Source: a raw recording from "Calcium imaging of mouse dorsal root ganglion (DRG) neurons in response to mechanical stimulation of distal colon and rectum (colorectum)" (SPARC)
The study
The authors harvest mouse colorectum with its spinal nerves and DRGs, keep them in warm Krebs solution, stimulate the colorectum mechanically and chemically, and image the ganglia to find which sensory neurons respond and where they lie.

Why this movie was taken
It is one of many recordings made to survey colorectal afferents across ganglia; nobody chose it for what it shows. It films the L5 DRG of mouse 20200923 (saline group), ex vivo and still connected to the colorectum. VGLUT2 sensory neurons express GCaMP6f (brighter when calcium rises); widefield. The file name gives graded distension (steps from 15 to 60 mmHg); onset times are not recorded. "Lyr2" probably means a focal layer, but this is not stated. Left: fluorescence as deposited, reduced in size. Right: same field, aligned, each spot's rise over baseline relative to its surroundings (black none, white 6%), lightly smoothed; it hides field-wide changes, and movement, focus shifts, debris or dust can light it up. 175 frames, one in 7 of 1225, so brief events can be missed. No time stamps (complete recordings of this series last about 30 to 35 s); scale unknown. Only a small share of a ganglion's neurons serve the colon.

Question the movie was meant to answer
Do any neurons in this ganglion change calcium during colorectal distension, and if so which, where and when?

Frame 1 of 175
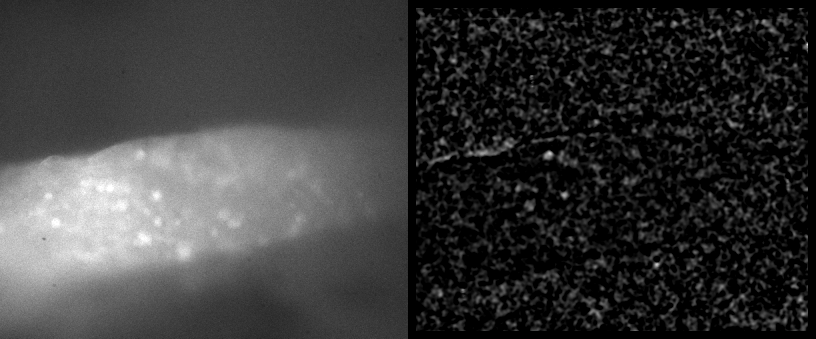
The L5 ganglion holds the cell bodies of pseudounipolar sensory neurons, each with one axon branch running to peripheral tissue and another toward the spinal cord. In a colorectal afferent, wall stretch opens mechanosensitive channels in the ending. Spikes travel up the axon, and those that invade the soma open voltage-gated calcium channels, so GCaMP6f brightens. In a similar preparation, low-threshold afferents answered every pressure step and high-threshold ones those of 30 mmHg and above; only 0.9% of 791 colorectal afferents lay in L5, all high-threshold [PMC6513768]. This ganglion may therefore contain few or none.

The ganglion looks mostly quiet now. Compact VGLUT2 somata stand out above a diffuse glow from out-of-focus cells and fibres, most densely toward one end. That steady brightness probably reflects differences in expression, depth or resting calcium, and does not by itself mean firing. Two somata, one just inside the upper margin and one deeper in the ganglion, already sit slightly above baseline. They may carry calcium from ongoing or recent firing, but the margin itself also lights up, which suggests that the tissue sits slightly off its baseline position, and that could produce the same signal. One frame cannot separate these, and nothing yet links either cell to distension.

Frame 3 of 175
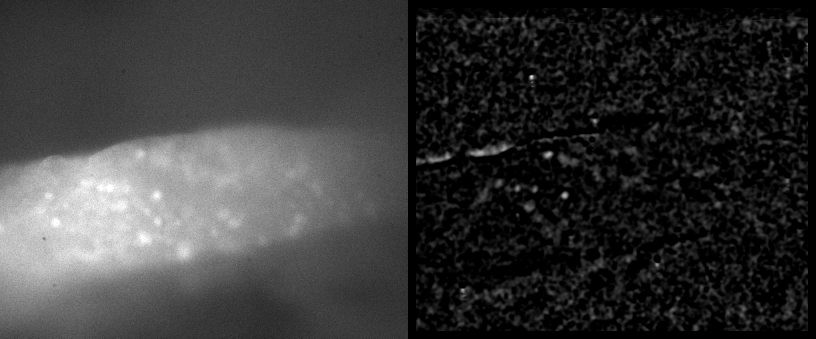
One spot in the densely packed end of the ganglion may be starting to load calcium over this short interval, probably about 0.4 s if the recording has the usual length. A soft patch there, in the noise at first, becomes just visible by the last frame. It is still too faint to call a response, but it is new, whereas the deeper soma and the one just inside the upper margin are already raised and fade slightly.

The tissue itself holds still: the ganglion keeps its position relative to fixed dust to well within a soma's width. The raised margin and the two somata are therefore not flickering with movement now. They probably carry a fixed offset from sitting at a different position or focus from the rest of the recording, although slow calcium clearance after earlier firing would also fade like this. Several small neighbours of the new patch appear faintly too, and none shows the steep rise expected of a strong spike burst. No afferent can yet be called distension-sensitive.

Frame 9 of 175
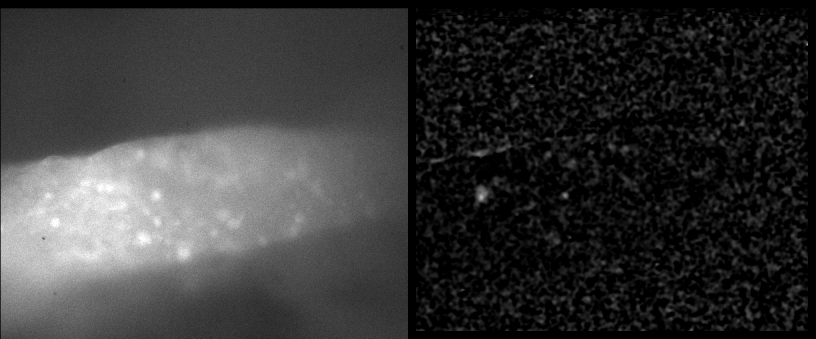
One neuron in the densely packed end of the ganglion is probably loading calcium, the first plausible response here. A compact patch strengthens to about 3–4% above its surroundings over most of this interval (about 1 s at the usual recording length) and then holds. It matches no conspicuously bright soma, so it is probably a neuron with low resting fluorescence or one lying slightly deep, which would also explain its soft outline. A gradual climb fits a spike train whose calcium entry outpaces clearance, since GCaMP6f reports a single spike faster than this.

The order of events matters. The ganglion stays still while the patch climbs, and only then, just before the end, jumps by about one soma width relative to fixed dust. Movement therefore cannot have produced the rise, and the patch survives the jump while the margin, outside specks and other faint somata fade. The deeper soma I followed fades with those artefacts, so its earlier signal was more likely displacement than lingering calcium.

A colorectum filling at the first pressure step could tug the nerve and cause such a jump. If so, this neuron began firing about a second too early to be answering it, which favours spontaneous activity.

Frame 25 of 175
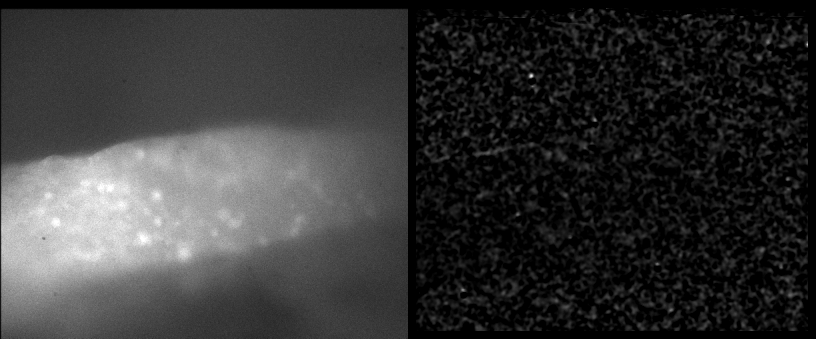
The probable responder in the densely packed end has finished its calcium transient. Its patch falls most over the first second or so after the plateau, lingers faintly, and is lost in the noise by the end of this roughly 3 s interval. This decline fits spiking that has slowed or stopped, leaving pumps, exchangers and mitochondria to clear somatic calcium and GCaMP6f to release it; other somata of this kind return to baseline within 1–2 s of firing [PMC6513768].

The time course strengthens the neuronal reading, because the ganglion hardly moves: it holds its new position, about one soma width from where it started, while the patch fades smoothly. The margin only flickers faintly.

No other soma shows a sustained rise. If this held displacement reflects a colorectum held at its first pressure step, that step recruits no visible low-threshold afferent, and the responder falls silent through it instead of firing on as a slowly adapting afferent would. Since its rise also came before the jump, spontaneous firing fits better than a rapidly adapting distension response. A repeat locked to a later jump would argue the other way.

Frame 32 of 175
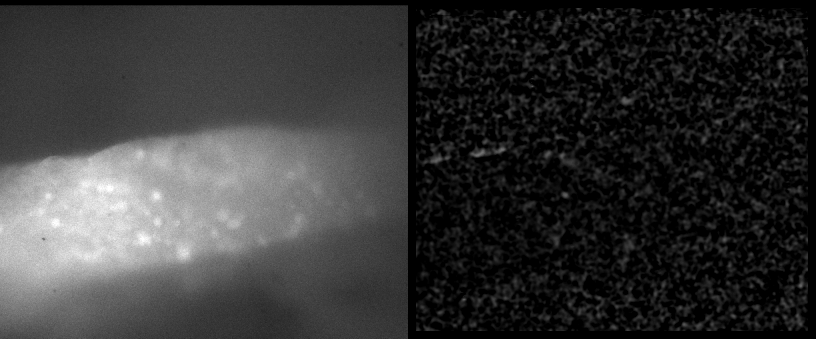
The ganglion slips back about halfway toward its starting position at the end of this interval, after roughly 4–5 s at its displaced plateau, and its neurons stay quiet. The timing is informative: this kind of preparation is distended in 5 s steps [PMC6513768], so the nerve was probably pulled when the colorectum filled and slackened when it emptied. That makes the plateau the likely first step, although no pressure trace confirms it.

The probable responder in the densely packed end does not reload calcium, either late in the plateau or as the tension eases, so there is still no repeat that could tie it to distension.

With the slip, one bright soma deeper in the ganglion and another just inside the upper margin rise faintly above baseline. I would not call either a calcium transient: the margin strengthens over the same last frames and dust outside the ganglion abruptly loses its signal. A small shift, perhaps with some defocus, would produce all of this. The opening frames, when the ganglion lay nearer this position, paired margin and somata similarly.

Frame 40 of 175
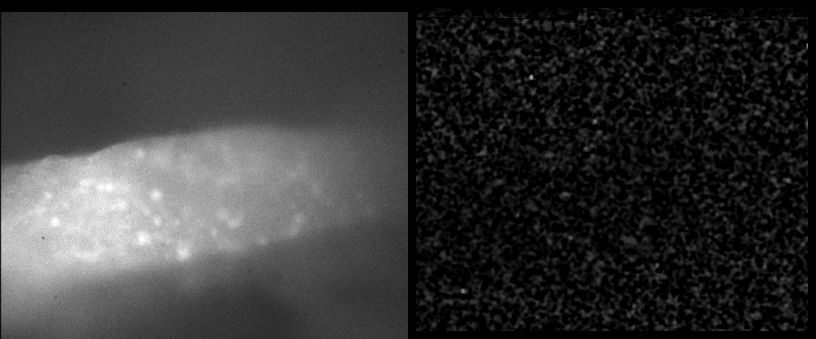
The ganglion rests for most of this interval, about 1.5 s at the usual recording length, and then jumps away again by almost one soma width, farther than before. No neuron gives a convincing calcium transient. The pause and the larger second jump fit a colorectum that emptied briefly and then filled at a higher pressure step, pulling harder on the nerve; this remains an inference from movement.

Two bright somata, one just inside the upper margin and one deeper, stay faintly raised during the rest and are clearest midway, when the margin is also strongest. Both then lose signal together with the margin as the tissue jumps relative to fixed dust outside it. Two firing neurons need not clear calcium in step with an edge that has no soma, so displacement fits better, though weak firing hidden beneath it cannot be excluded. If pressure rose at this moment, their dimming is also the opposite of recruitment.

They appear to be the same two cells that were raised at the start, which suggests that the ganglion revisits similar positions at rest. The probable responder in the densely packed end remains silent through the jump.

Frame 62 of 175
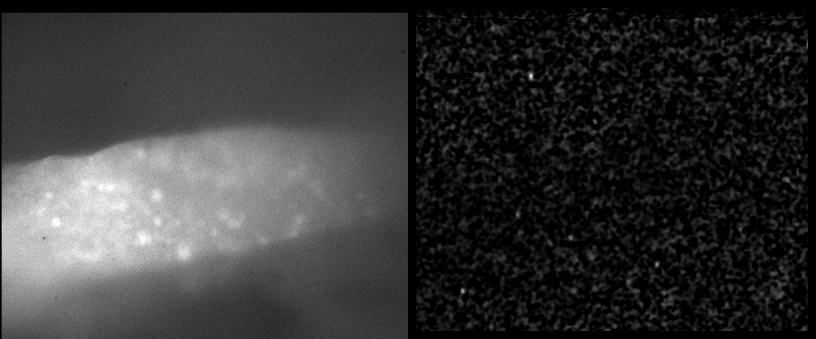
The ganglion is held displaced throughout this interval, about 4 s at the usual recording length, and no neuron gives a convincing calcium transient. It stays steady at its second, farther plateau, as a nerve would if the colorectum were held at the second pressure step. If so, a pressure that should engage low-threshold afferents, and at 30 mmHg the high-threshold ones found in L5 by others [PMC6513768], recruits none of the visible cells. The earlier probable responder also stays silent.

The soma just inside the upper margin rises faintly early on and soon falls back, while the nearby margin also flickers. That is the movement-linked pattern this cell has shown before, so I would not count it as firing.

A faint, broad patch builds and weakens again beyond the ganglion's lower edge, where no somata are visible. It is probably out-of-focus tissue or floating material. Two pinpoint signals in the ganglion are smaller than somata and appear together with the dust specks outside, so they are poor candidates for neurons. Brief spiking, or a responder outside this focal layer, remains possible.

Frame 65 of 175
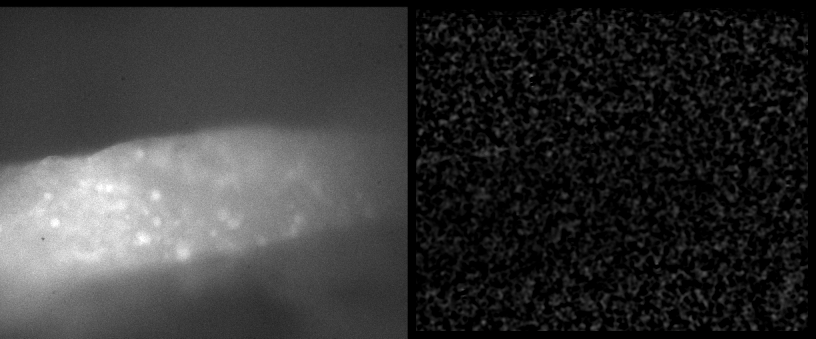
The ganglion slides back most of the way to its resting position over this short interval, about 0.5 s at the usual recording length, and its neurons stay quiet. It holds its plateau at first and slips in the last sample, about 5 s after it jumped there. That again matches the length of one distension step, so the pull on the nerve probably ended as the colorectum emptied.

No soma rises above baseline as the tension eases, so there is no visible off-response, and the earlier probable responder in the densely packed end shows no clear return. A spike burst late in the plateau should have left a decaying calcium signal over this time, so strong firing in the visible cells is unlikely, though a few spikes could hide in the noise.

The two pinpoint signals within the ganglion lose their signal in step with the specks outside, which supports reading them as dust rather than neurons. The upper margin brightens faintly after the slip, as it did after the previous one. The broad patch beyond the lower edge weakens with the movement, again with no cell to assign it to.

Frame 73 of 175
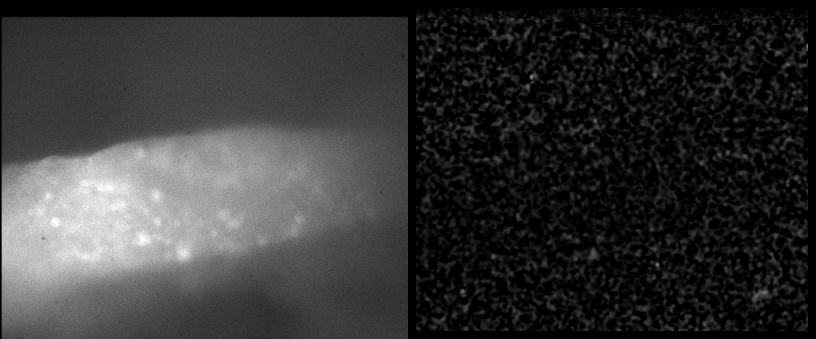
The ganglion rests for about 1.4 s and then makes its largest jump so far, a little more than one soma width, and no neuron shows a convincing calcium transient. This third jump, after another short rest and again to a farther position, makes graded colorectal filling the likeliest cause: each higher pressure would pull the nerve harder.

At rest, the deeper bright soma and the one just inside the upper margin are faintly raised while that margin is bright. Both dim within a frame or two of the jump. They have now tracked the margin through several changes of position, so displacement or a small focus shift explains them better than firing, and they dim when pressure probably rises.

With the jump, a faint signal appears at a bright soma on the lower margin, and a patch beyond that edge strengthens where no cell is visible. Their shared timing favours movement, although a calcium rise in the marginal soma could only be excluded by seeing how it behaves while the position is held. The earlier probable responder gives at most a weak flicker just after the tension eased, and nothing at the jump itself.

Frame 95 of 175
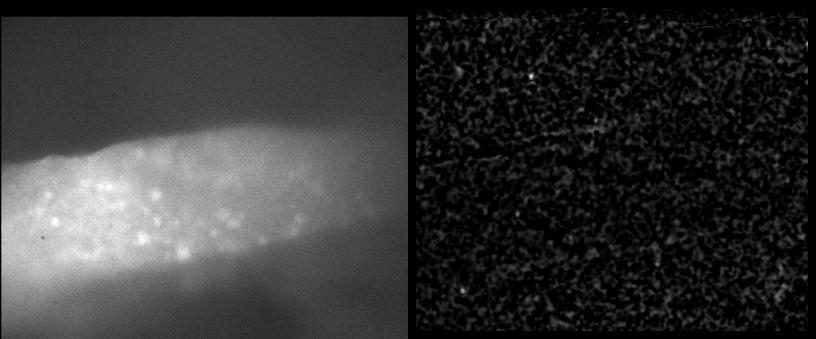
The ganglion is held at its third, farther plateau throughout this interval, about 4 s at the usual recording length, and its neurons give no convincing calcium transient. The steady offset fits a colorectum held at the third pressure step, which should be well above the threshold of low- and high-threshold afferents alike.

The marginal soma I left open stays faintly raised for the whole plateau. It neither decays, as the calcium of a brief burst would, nor climbs, and nearby cell-free stretches of margin and the patch beyond the lower edge stay raised with it. A fixed displacement explains this more simply than firing, although steady tonic discharge would also plateau. The deeper bright soma and the one just inside the upper margin show the reverse, staying at or below baseline throughout. Opposite offsets in cells on opposite sides of the ganglion fit tilting or bending of the tissue.

A tiny spot in the densely packed end is too small to be a convincing soma and is probably dust. The earlier probable responder shows no second transient. Sparse spiking, or responders outside this focal layer, would be missed.

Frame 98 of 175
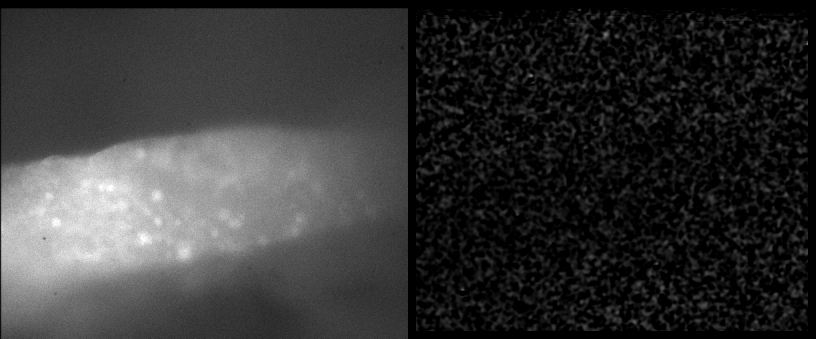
The ganglion slides back toward rest over this interval, about 0.5 s at the usual recording length, and its visible neurons remain quiet. It holds almost still at first, then moves in two steps, the second larger, about 5 s after it was displaced. This is the third time a plateau of that length has ended so, and easing tension as the colorectum empties is the likeliest reason.

The return works as a rough control. The marginal soma loses most of its signal within about half a second, together with the dust specks, the patch beyond the lower edge and the bare margin. Calcium loaded by sustained firing would probably have left a decaying remnant, since DRG somata take 1–2 s to recover in similar recordings [PMC6513768], so displacement now looks still likelier for its plateau. The soma just inside the upper margin meanwhile begins to regain the faint rise it shows at rest.

The tiny spot in the densely packed end fades with the outside specks, supporting dust. The earlier probable responder shows no signal, so no off-response appears here, although weak or brief firing could be missed.

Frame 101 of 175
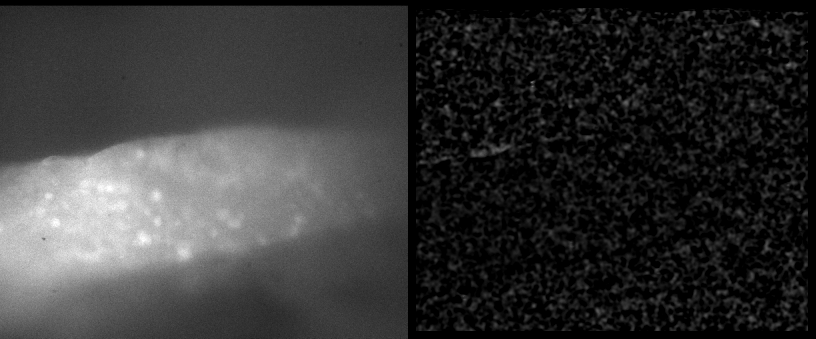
The ganglion settles the last little way back toward its resting position, and none of its visible neurons shows a calcium rise over this interval, about 0.5 s at the usual recording length. It creeps rather than jumps, as a nerve would when tension has just been released.

The upper margin beside the densely packed end brightens as the ganglion settles, as in the two earlier rests. The soma just inside that margin regains a faint rise, and the deeper soma a weaker one, while the lower marginal soma and the outside dust sink into the noise. Each of these signals now follows position in a repeatable way, raised at rest for some and raised under displacement for others, which is what tilting or refocusing tissue would do and not what independent neurons would do.

A faint streak toward the sparser end appears in one sample and is gone in the next, so I would not count it as a response. The earlier probable responder remains close to the noise. If the colorectum has just emptied, no visible afferent marks the release with firing.

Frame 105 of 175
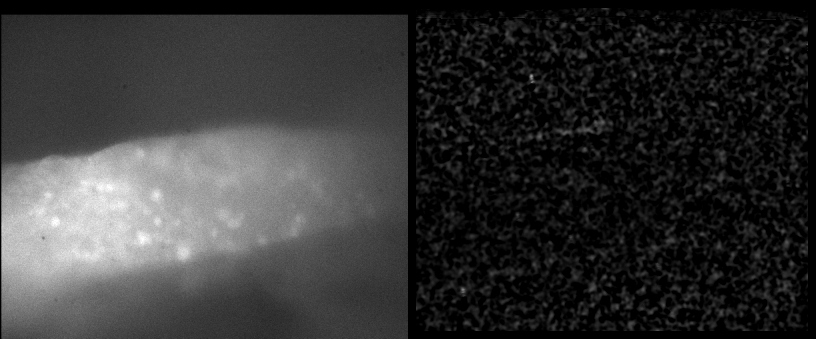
The ganglion rests for most of this interval, about 0.7 s at the usual recording length, and then starts a fourth jump at the last sample, while its neurons stay quiet. The rest has again lasted about 1.5 s, so this is probably the nerve being pulled as the colorectum begins to fill at its fourth pressure step. The regular rhythm makes random bath flow a poor explanation.

Specks outside the ganglion light up with the jump. The upper margin beside the densely packed end fades, and a fainter stretch nearer the middle of that margin appears. The same switch along the edge has accompanied earlier displacements and suggests that the ganglion tilts or bends slightly as well as sliding. The somata just inside the upper margin and deeper dim with that switch.

The lower marginal soma is just beginning to reappear, as it did at the previous jump. A faint patch near the lower margin is barely above the flicker, so I would not assign it to a cell. The earlier probable responder shows no clear rise. A calcium response to this step may yet follow.

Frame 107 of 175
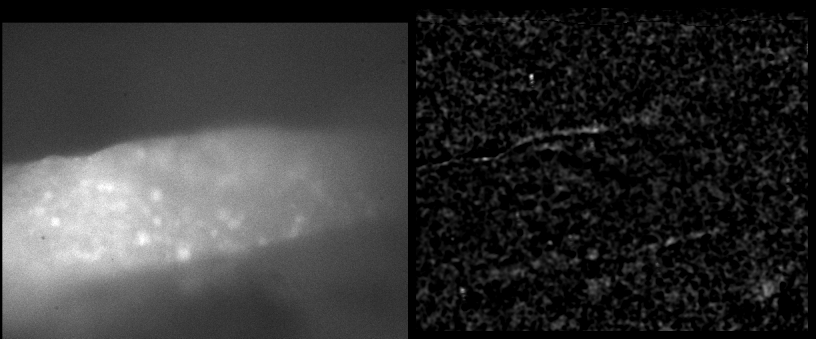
The ganglion completes its fourth and largest jump within one sampled frame and then holds, about 0.4 s in all at the usual recording length, and no neuron gives a convincing calcium transient. It now lies about two and a half soma widths from its starting position. With four jumps, each going farther, the movement mirrors a four-step distension series, so this is probably the highest pressure, 60 mmHg, pulling hardest on the nerve.

The upper margin lights up along most of its length and the lower margin brightens toward the sparser end. Edges on both sides changing at once suggest that the ganglion tilts, stretches or changes focus as well as sliding.

Several bright somata on the lower margin, including the marginal one seen earlier, appear faintly with the jump. They rise together with cell-free edge and with patches beyond it, so displacement explains them better than simultaneous firing. The probable responder in the densely packed end stays silent, although a high-threshold afferent should be firing now. While the ganglion holds still, a soma that keeps climbing or decays on its own would point to calcium; an unchanging offset would point to movement.

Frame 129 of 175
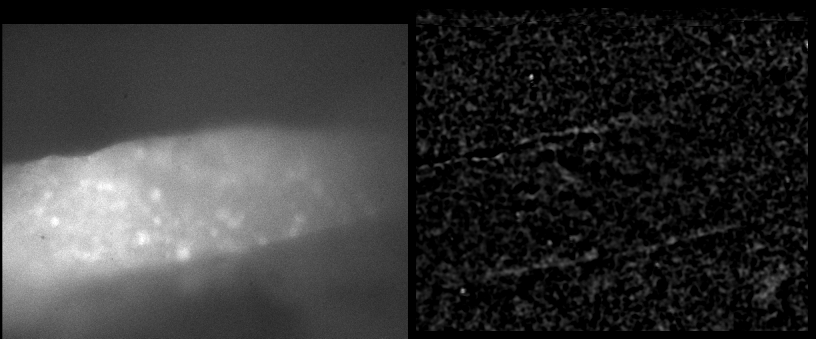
The ganglion stays at its farthest position for the whole of this interval, over 4 s at the usual recording length, and its visible neurons give no convincing calcium transient. It even creeps slightly farther, as connective tissue would under a steady pull, so this is probably the colorectum held at the highest pressure step.

This helps with the test I set last time. The marginal soma and a neighbour on the lower margin remain faintly raised, flickering with neither a sustained decay nor an independent response. The cell-free edges on both sides persist with them, as does the patch beyond the lower margin. The slight climb of the marginal soma late in the plateau goes with the creep. The same soma was raised less at the smaller displacements. Read alone, such grading could pass for a neuron encoding pressure, but bare edge grades in the same way, so displacement explains it better; weak tonic firing beneath it cannot be excluded.

A faint haze below the upper margin does not stand out from the flicker. The earlier probable responder stays silent. A slowly adapting high-threshold afferent in this layer should have loaded calcium now, and none visibly does.

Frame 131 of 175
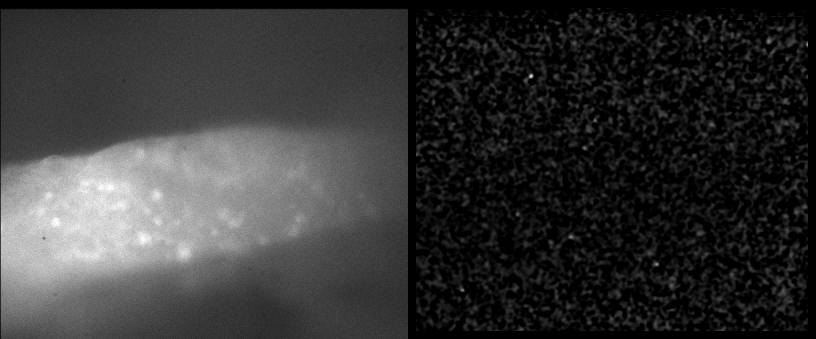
The ganglion slides back toward rest over about 0.4 s at the usual recording length, and its visible neurons are quiet once it gets there. It has spent about 5 s displaced, the length of the earlier plateaus, so tension on the nerve probably eases as the colorectum empties after its highest pressure step. It moves relative to the fixed dust in a larger step and then a smaller one. With the first step both margins lose most of their signal, as does the patch beyond the lower edge, and the second leaves them in the noise.

The marginal soma and its neighbour vanish with these cell-free structures. Their plateau was therefore almost certainly displacement, which weakens the tonic-firing alternative I left open: pumps and exchangers would probably need longer to clear a soma loaded by sustained spiking, and would not keep pace with bare edge. Only pinpoints remain, most of them sharper and smaller than somata and probably dust.

The earlier probable responder stays silent, and no other afferent marks the release.

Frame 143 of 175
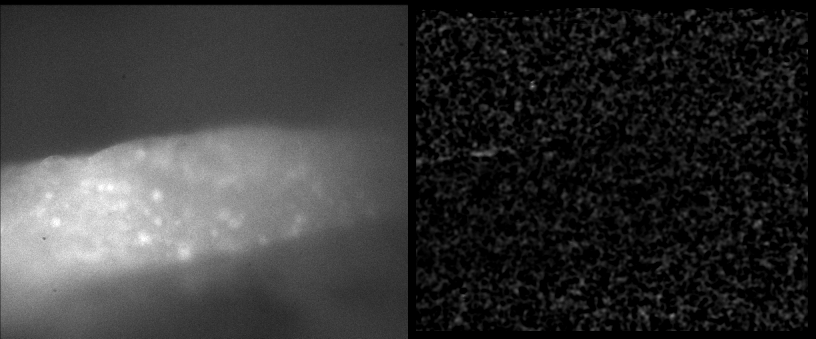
The ganglion creeps the rest of the way back toward its resting position over roughly 2.3 s at the usual recording length, and its visible neurons stay quiet. The movement is slow and decelerating, unlike the earlier jumps. Viscoelastic recoil of the nerve and connective tissue after the strongest pull would look like this, though slow emptying of the colorectum could contribute. Muscle contraction is less likely if the bath contained nifedipine, as in this group's published solution [PMC6513768].

The pinpoints I called dust dim as the offset shrinks, which supports the reading. The upper margin beside the densely packed end strengthens slowly, as it has at each rest. The soma just inside that margin and the deeper one regain a little of their resting signal, again with the tissue's position, while the lower marginal soma and the earlier probable responder remain in the noise. A faint spot near the sparser end in the last sample is hardly above flicker.

If pressure is off now, the silence says that the highest step left no visible after-discharge; sparse spiking could still be missed.

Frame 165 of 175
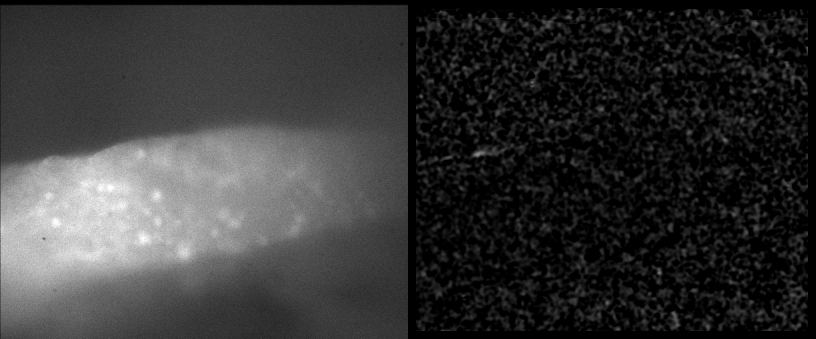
The ganglion's neurons stay quiet over this interval, about 4 s at the usual recording length, and the tissue is at rest. Its position relative to fixed dust no longer changes, so the recoil has finished and the colorectum is probably undistended. The upper margin beside the densely packed end stays raised with little further change, as at the earlier rests.

This stretch works as a control with almost no movement. The earlier probable responder and the lower marginal soma remain in the noise, and the somata just inside the upper margin and deeper keep only their faint resting offset. A faint streak inside the ganglion appears in a single sample, too briefly to assign to a cell. No neuron fires spontaneously in a burst like the early one, so such events are rare in this layer.

Because pressure is probably off, the silence cannot test distension sensitivity. It does show that no visible soma carries on firing after the highest step, as a sensitised afferent with after-discharge might. Sparse spiking, or neurons outside this focal layer, could still be missed.

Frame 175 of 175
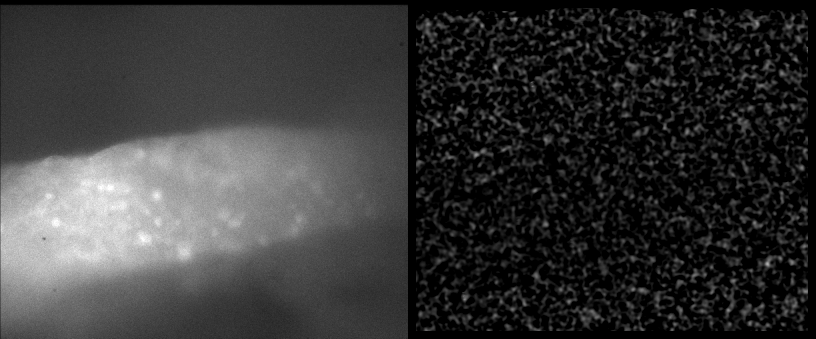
The ganglion ends the recording quiet and at rest. Over this last interval, about 2 s at the usual recording length, it holds the same position and no soma loads calcium. The upper margin beside the densely packed end stays faintly raised until the last sample, where it sinks into stronger flicker. Because that flicker rises across the whole field, including where there is no tissue, it is probably measurement noise, and the margin's loss need not mean the ganglion has moved.

Across the recording, the ganglion was displaced four times, each time farther and for about 5 s, which probably marks the four pressure steps. One neuron in the densely packed end gave a probable calcium transient that began before the first displacement and did not recur at any later one, so spontaneous firing is the best reading. The other somatic rises followed tissue position. Thus no visible neuron in this layer was recruited by distension, which fits L5 holding under 1% of lumbosacral colorectal afferents in a similar preparation [PMC6513768]. Sparse spiking and responders at other depths remain possible.

